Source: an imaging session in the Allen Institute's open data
# Two interneurons that lock on for a minute, in the visual cortex of a mouse that ran instead of working

For 49 minutes, one inhibitory neuron about 200 µm deep in this mouse's primary visual cortex behaved like those around it. Then its calcium signal doubled, stayed there for more than a minute, and collapsed. Five more plateaus followed, about one every five minutes, whatever was on the screen. A second cell had one. The episodes resemble a self-sustaining kind of firing that physiologists provoke in interneurons with electrodes. Here there was no electrode.

The mouse had been trained to lick when a picture changed, but on this day it earned two rewards from 349 changes, barely licked at five free ones, and ran about 2.4 km. The session therefore shows cortical inhibition during sustained fast running, with vision almost free of licking and reward.

## The circuit and the experiment

Inhibitory interneurons are a minority of cortical neurons, and other work has divided them into families. Parvalbumin cells rapidly inhibit the cell bodies of excitatory neurons. Somatostatin cells inhibit their dendrites. VIP cells mainly inhibit somatostatin cells, which inhibit them in return. Neurogliaform cells spread slow inhibition through a dense local axon. In this eight-month-old male, the calcium indicator jGCaMP8s was targeted to all inhibitory neurons, so every family name attached to a cell below is a guess.

A two-photon microscope followed 773 cell bodies in eight stacked planes, each 400 µm across, about 9.5 times a second. The planes lay 45 to 380 µm deep, roughly from layer 1 to layer 4. The mouse, head-fixed on a running disc, saw five minutes of grey screen, an hour of flashed photographs, five more minutes of grey, and a short film repeated ten times. Each flash lasted a quarter of a second and was followed by half a second of grey. One of eight pictures repeated until another replaced it, and 180 flashes were omitted without warning. In this protocol these pictures are a second set, introduced after training and already seen in an earlier session.

Activity below means a cell's brightness above that of the surrounding tissue. It is usually given in SD, the standard deviation of that cell's signal over the session. A response is the rise from just before a flash or omission.

## Two cells switch into a long-lasting high state

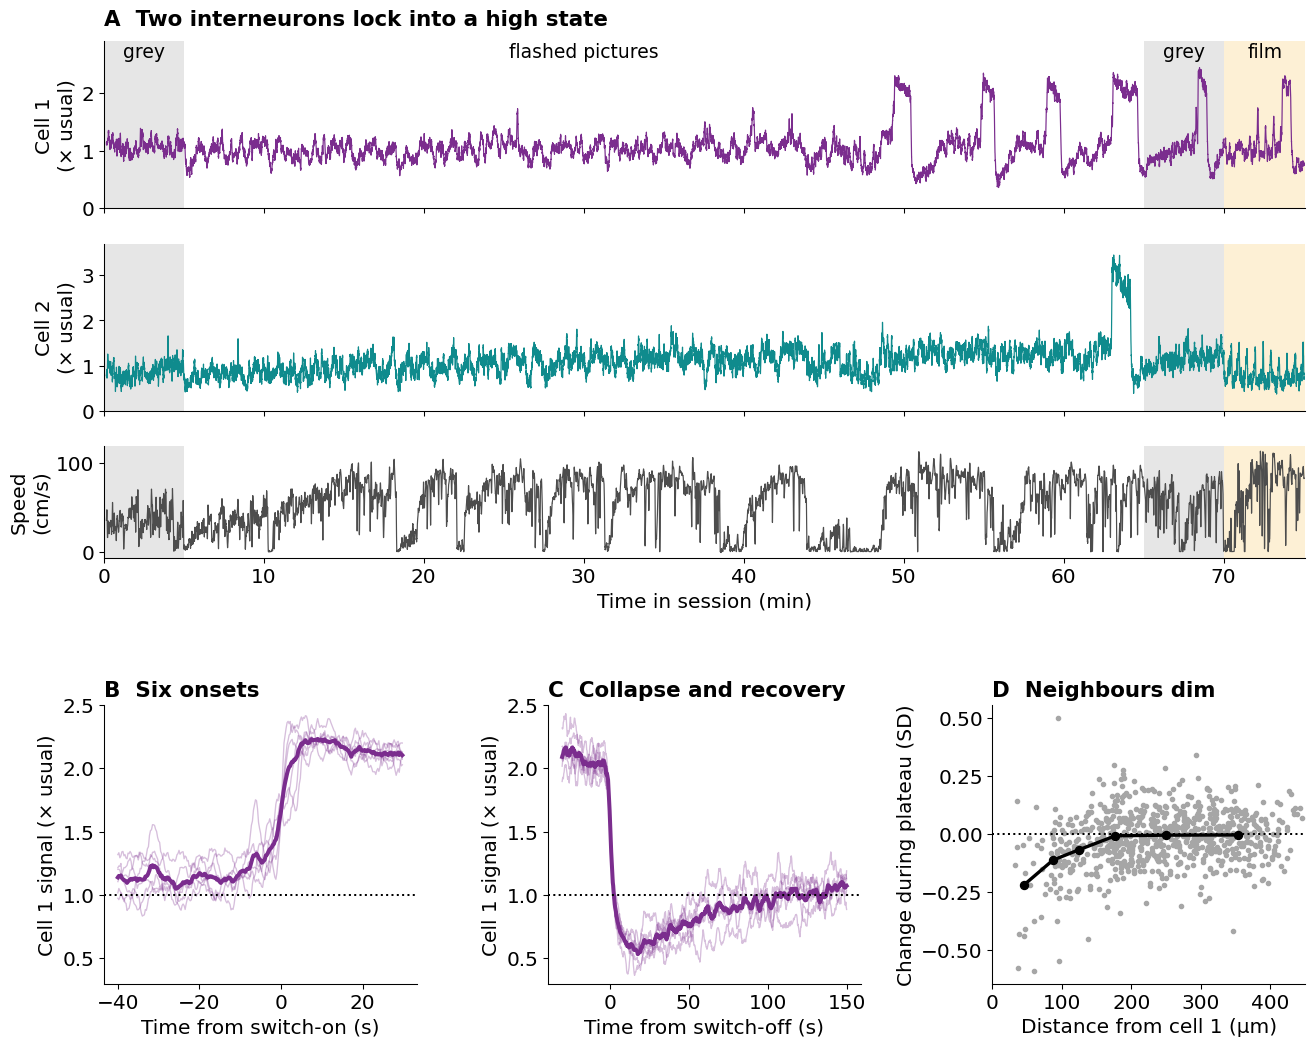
The first cell's six plateaus lasted from 33 to 94 seconds (panel A). Their length varied almost threefold, but their height hardly varied at all: each averaged 2.0 to 2.2 times the cell's usual signal. They began 4.1 to 5.5 minutes apart. Four came during the flashed pictures, one on the grey screen and one during the film.

Every episode had the same shape (panels B and C; thin lines are single episodes). The signal crept up to 1.2–1.5 times its usual level, jumped within a few seconds, and then sagged slightly as it held. It ended in a fall to 50–72% of the usual level, from which the cell needed nearly two minutes to recover. The first plateau began 44 seconds after the mouse resumed running from its longest rest. All six began during running, but the mouse was nearly always running, and one plateau held through about ten seconds of near standstill.

The second cell, 179 µm deep and about 190 µm to one side, had a single plateau of 71 seconds at almost three times its usual signal, followed by the same undershoot. It switched on four seconds before the first cell's fourth episode and switched off 27 seconds before that episode ended. Onsets this close would occur by chance about 3% of the time, which is only a hint from one coincidence noticed afterwards. No other cell showed such flat-topped episodes. Both cells had large bodies, and before their plateaus both were moderately excited by running.

Movement of the brain is an unlikely cause. The first cell straddled two imaging planes and doubled in both at once, whereas a vertical shift would have brightened one view and dimmed the other. The population as a whole did not rise with it.

The closest known phenomenon is barrage firing. In brain slices, some interneurons add up hundreds of their own spikes and then fire persistently from the far reaches of the axon, occasionally recruiting a second cell (Sheffield and colleagues, 2011). In anaesthetised mice, about 850 imposed spikes triggered it in 61% of neurogliaform cells, and it lasted 36 seconds on average. Fast-spiking cells in slices did it less readily (Suzuki, Tang and Bekkers, 2014).

My guess is that running drove these two cells past a similar threshold, although earlier runs of up to seven minutes had not, and that a slow recovery process spaced the episodes. Calcium is not spikes, however. Release from internal calcium stores, or stress from an hour under the laser, could also produce plateaus, and their late appearance fits stress as well as it fits accumulated firing.

## The plateau may quieten nearby cells

If the first cell was firing, it should have inhibited its neighbours, and there is some sign that it did (panel D; each dot is a cell). With fluctuations shared by the whole field set aside, most of the 13 interneurons within 60 µm dimmed during plateaus, by about 0.2 SD on average. Cells 60 to 100 µm away dimmed by about 0.1 SD, and the effect had gone by about 150 µm. Fewer than 1% of time-shifted comparisons gave as much dimming among the cells within 100 µm. That reach would suit the local axon of a basket or neurogliaform cell, though the latter usually has a small body.

The evidence is uneven. The dimming appeared in the four plateaus during flashed pictures but not in the last two. With the shared fluctuations left in, near and distant cells did not differ reliably (p = 0.09). The second cell's neighbours dimmed only marginally during its one episode.

## Interneurons signal changes that the mouse does not report

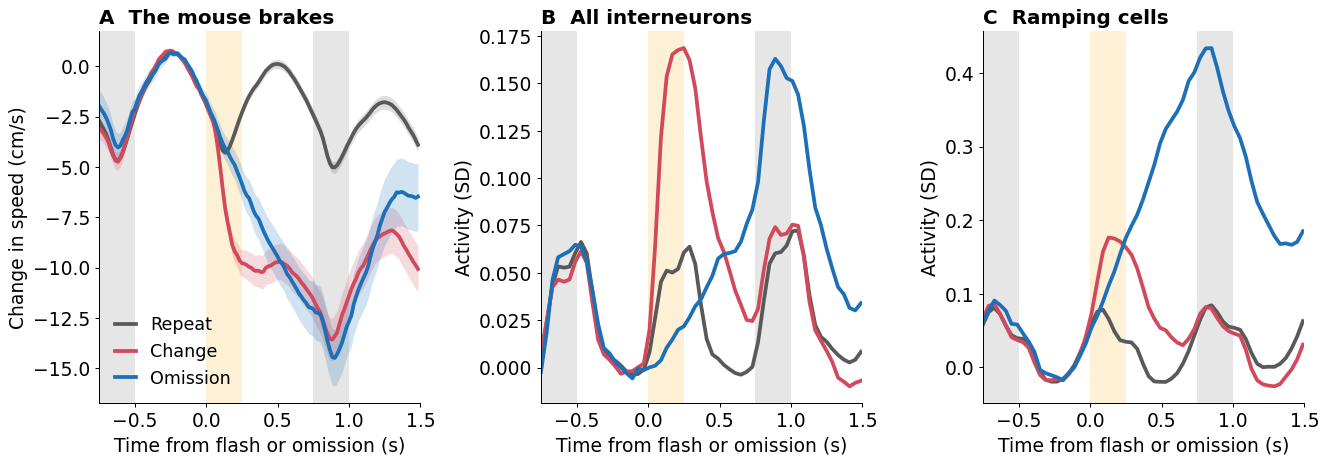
The mouse ran for 89% of the task, and its median speed was 63 cm/s. Although it hardly licked, its legs followed the screen (panel A; yellow marks the flash or omission in question, grey the neighbouring flashes). It began to slow a quarter of a second before each flash and sped up again when the picture proved to be a repeat. When the picture changed, it braked by about 10 cm/s, and the difference was detectable within about 0.12 seconds. It slowed on 80% of the changes it met while running, against 49% of repeats. When a flash was omitted, it kept slowing until the next one arrived. Its failure to lick was therefore not a failure to see.

The interneurons responded 2.8 times as strongly to a changed picture as to a repeated one (panel B). The change reliably boosted 350 cells (45%) and reduced only five. Most of the boost had gone by the next flash. From the population's response to a single held-out flash, a change could be told from a repeat 84% of the time.

Braking did not produce this response. It measured 0.17 SD when the mouse braked hard, 0.15 SD when it did not brake, and 0.16 SD on the 16 changes when it stood still. Over the hour, cortex and behaviour drifted apart. Braking at changes, though not at omissions, faded from 14 cm/s in the first third to 6 cm/s in the last, while the interneurons' response held, at 0.15 and then 0.17 SD.

The probable mechanism is adaptation. Repetition weakens the excitatory pathways carrying one picture, a new picture arrives through rested ones, and interneurons pool the result. Whatever weakened the braking seems to have acted elsewhere than on this pooled signal.

## The response to a missing picture looks like a return toward the blank-screen state

When a flash was omitted, 236 cells (31%) climbed steadily until the next picture, and 105 (14%) fell. The climb began in the ordinary gap between flashes and simply continued, with no obvious jump when the picture was due (panel C above). In cells picked on half of the omissions, it averaged 0.35 SD on the other half and was present on 94% of them.

The ramp mirrors the mouse's slowing, but it did not depend on it. It was 0.37 SD when the mouse braked and 0.36 SD when it kept its pace. A smaller ramp, about 0.2 SD, remained on the few omissions when it stood still. Which picture was missing made no detectable difference.

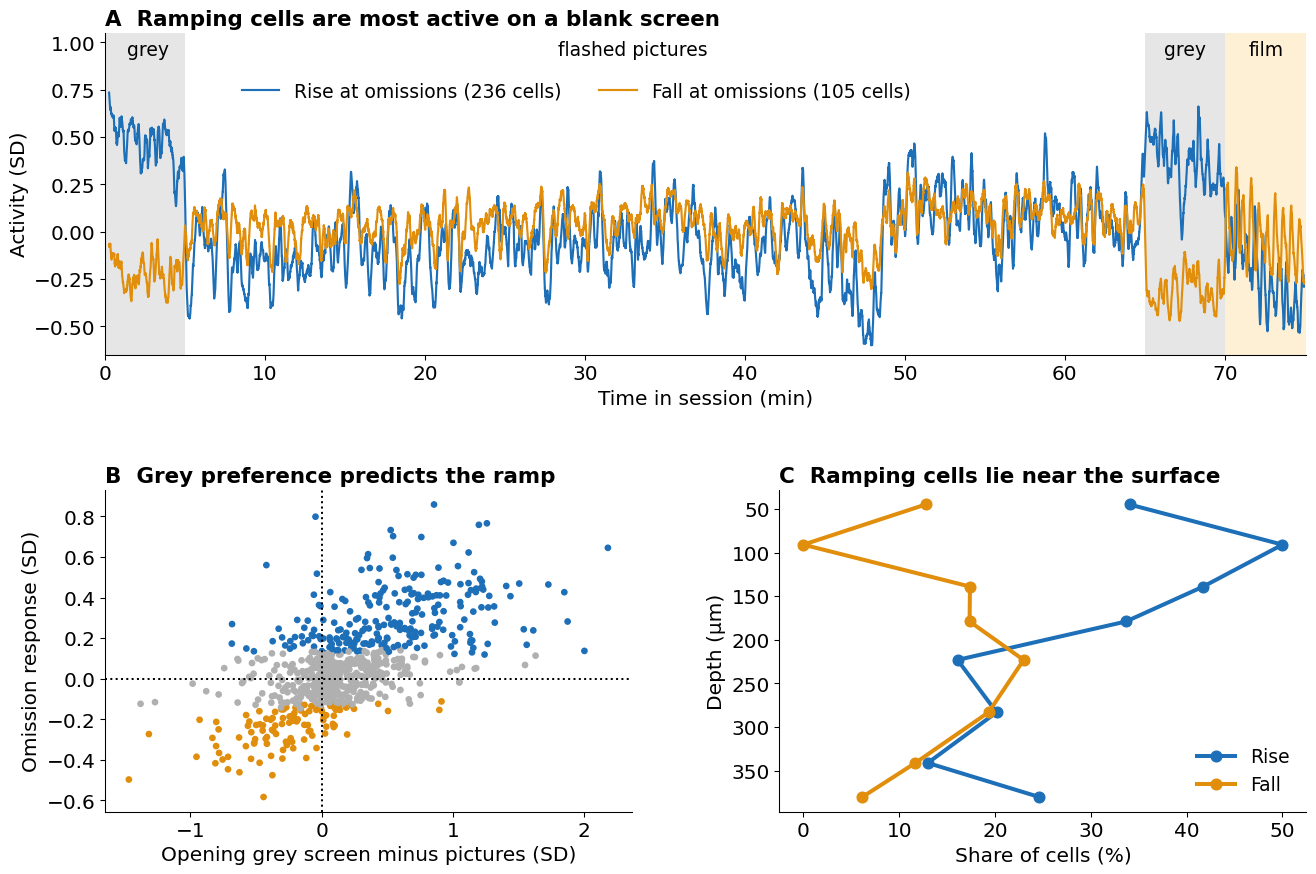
The long grey periods suggest what the ramp is (panel A). Ramping cells were already highly active before the first picture of the day, when there was no rhythm to predict. Their activity was about 0.4 SD on grey, −0.05 during the flashes and −0.23 during the film. An omission lifted them from their low point between flashes to about 0.2, part of the way back. After the final flash they kept climbing for about two and a half seconds, overshot, and then stayed high.

Across all cells, preference for the opening grey screen over pictures predicted the omission response with a correlation of 0.62, with the mouse running in both conditions (panel B). Of the ramping cells, 92% were less active during the film than on the grey screen before it.

These cells were concentrated near the surface (panel C). They made up half of the interneurons at 91 µm, 40% across the upper four planes and 18% across the lower four. Deep cells gave noisier signals, but the difference remained among cells with clean ones, at 58% against 30%.

VIP cells are known to ramp through omissions of familiar pictures (Garrett and colleagues, 2020) and to be suppressed by high contrast (Millman and colleagues, 2020). Electrical recordings in this task also show ramps that pass uninterrupted through the omission (Nitzan and Buzsáki, 2025). The simplest reading here, which needs no prediction error, is that pictures hold these cells down, perhaps through somatostatin cells, and that the suppression wears off over a second or two. The reading is incomplete, though. About half of the ramping cells were also boosted by a change of picture, so they probably receive visual excitation as well. And since the mouse plainly anticipated the flashes, expectation may contribute.

## Running excites deeper interneurons and suppresses a smaller, shallower set

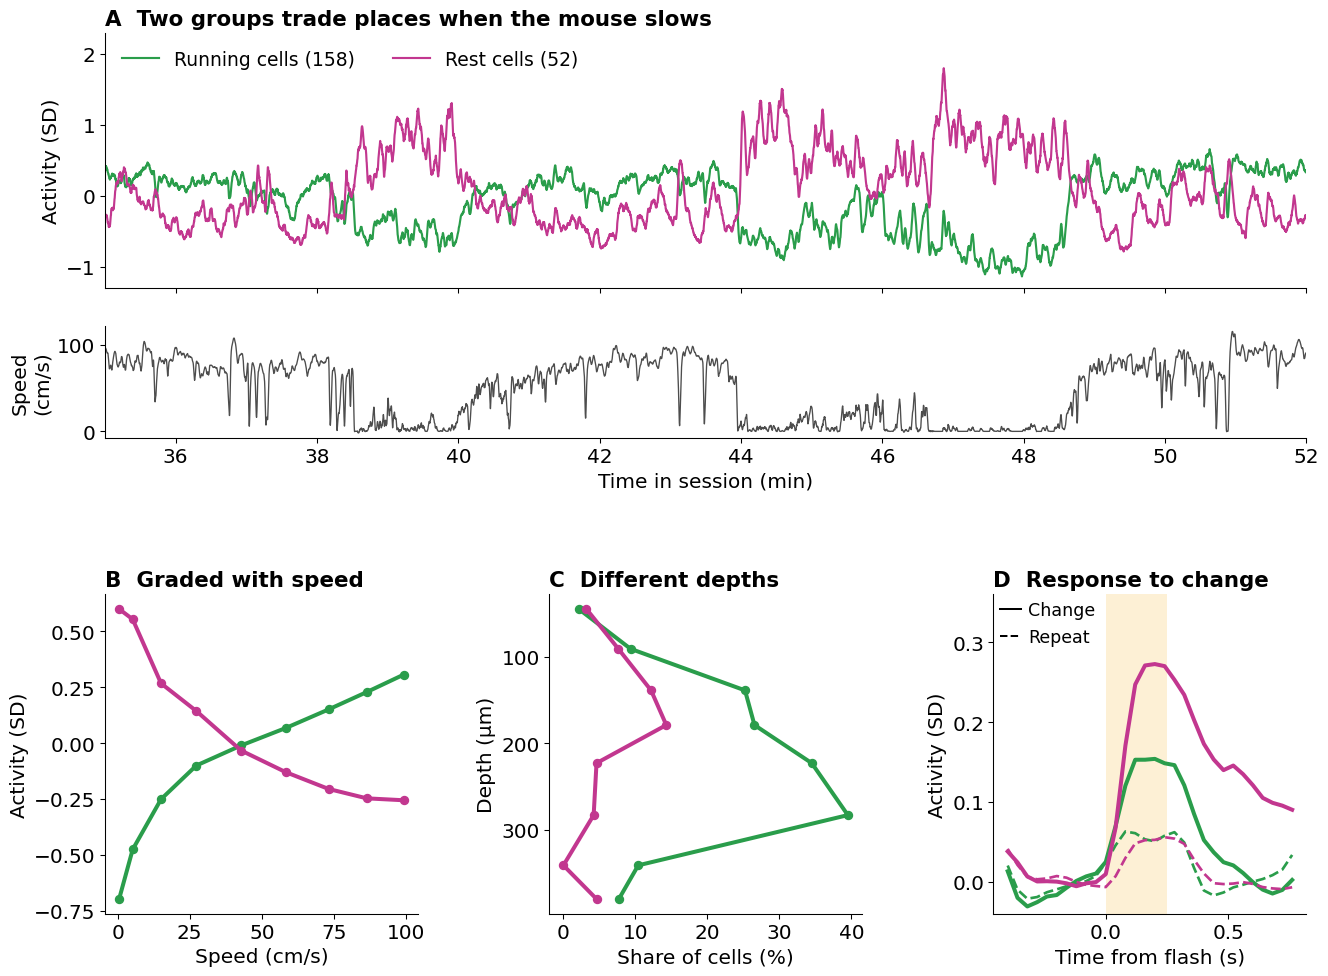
Activity reliably rose with speed in 52% of the interneurons and fell in 23%. At the two ends of this continuum were 158 "running cells" and 52 "rest cells", whose correlations with speed lay beyond +0.3 and −0.3. They traded places whenever the mouse slowed (panel A). Between standstill and speeds above 60 cm/s, the typical running cell brightened by 46% and the typical rest cell dimmed by 30%.

Neither group was a simple switch (panel B). Running cells changed most steeply at low speeds but were still climbing near 100 cm/s, while rest cells levelled off at about 80 cm/s. The whole population accounted for 86% of the variance in speed in held-out stretches of the session. Running cells lagged speed by about 0.3 seconds and rest cells by about 0.9.

The two groups had different depths (panel C). Running cells rose from 2% of interneurons at 45 µm to 39% at 283 µm; their apparent scarcity deeper still may reflect poor signals. Of the 52 rest cells, 37 lay between 91 and 179 µm. Running thus shifts the balance of active interneurons toward the deeper part of layer 2/3.

Each cell's relation to speed was stable, with a correlation of 0.91 between the halves of the task. It did not need pictures, since virtually all rest cells kept their sign on the grey screen, and it was unchanged away from bouts of licking. Five speed-sensitive cells were visible in two planes, and each changed in the same direction in both, which argues against brain movement.

Work that identified interneurons by their genes found that most VIP cells prefer running, whereas putative basket cells, some somatostatin cells and some neurogliaform cells prefer rest (Bugeon and colleagues, 2022). Differing sensitivity to arousal transmitters such as acetylcholine is a likely cause. The slower response of the rest cells here would fit either such a transmitter or inhibition from the running cells.

## The cells that running suppresses respond most to change

One might expect the rest cells to be unresponsive in a mouse running this fast. Instead they carried the stronger change signal (panel D). A change boosted 79% of them, against 44% of running cells, and the median boost was 0.18 SD against 0.07. The two groups responded about equally to repeats. Rest cells kept their advantage on trials without braking, and against running cells with equally clean signals. Other equally clean cells fell in between, at 0.14 SD.

In a running mouse, rest cells answered a change about six times as strongly as a repeat, and running cells about twice as strongly. Running raised the running cells' response to repeats from 0.02 to 0.07 SD while leaving their response to changes much the same. It did not reliably alter the rest cells' response to repeats, and they favoured changes at least fourfold on the few trials at standstill too. Their selectivity therefore does not seem to come from being held down. My guess is that their inputs adapt more strongly.

Rest cells also fluctuated together. With speed and picture accounted for, pairs of them correlated at 0.22, against 0.08 for pairs of running cells, although cleaner signals explain some of that gap. What remained in each group also rose and fell with the ramping cells (correlations near 0.6 for both). Some further input, perhaps arousal that speed does not capture, appears to reach all three.

## Picture preferences drift gradually across the cortex

Most interneurons (86%) distinguished among the eight pictures, but only faintly: the picture explained a median 6% of a cell's variation from flash to flash. Together they identified the picture on 98% of held-out repeated flashes. These preferences were mainly sustained levels of calcium rather than brief responses, and the end of the grey gap still gave the picture away 90% of the time. They were partly shared, and one picture was the least effective for 30% of all cells.

Similarity of preference fell smoothly with sideways distance. Among 455 cells with clear signals, pairs in different planes had preferences correlated at 0.16 when they were 20 to 50 µm apart sideways, and at 0.06 when more than 300 µm apart. No shuffle of their positions produced so steep a fall. Responses to running and omissions showed almost no sideways clustering.

Depth mattered too. Close neighbours in one plane correlated at 0.21, and pairs stacked more than 110 µm apart at 0.16; among the brightest cells the figures were 0.24 and 0.12. Shared fluctuations weakened similarly, from 0.12 for close neighbours to 0.06 for stacked pairs.

The sideways drift probably reflects the cortical map of visual space, in which nearby cells view the same part of each photograph. The surrounding fibres showed the same drift far more strongly, so their stray light may exaggerate it, although it survived a stronger correction for that light.

## How far this goes

This is one session in one mouse, with no pupil measurement and no excitatory cells. The fibres around the cell bodies responded strongly to pictures, so the fractions of responsive cells, and the ratios of change to repeat responses, depend on how much of that glow is discounted. The figures above discount it in full. A milder correction raises the share boosted by a change from 45% to 93%, and the share of ramping cells from 31% to 45%. Discounting a fifth more lowers both to about a quarter and erases the average response to repeats. The plateaus are plain even in uncorrected brightness. Whether they are barrages of spikes, and whether the two cells are neurogliaform, would take electrical recording and molecular identification to settle.

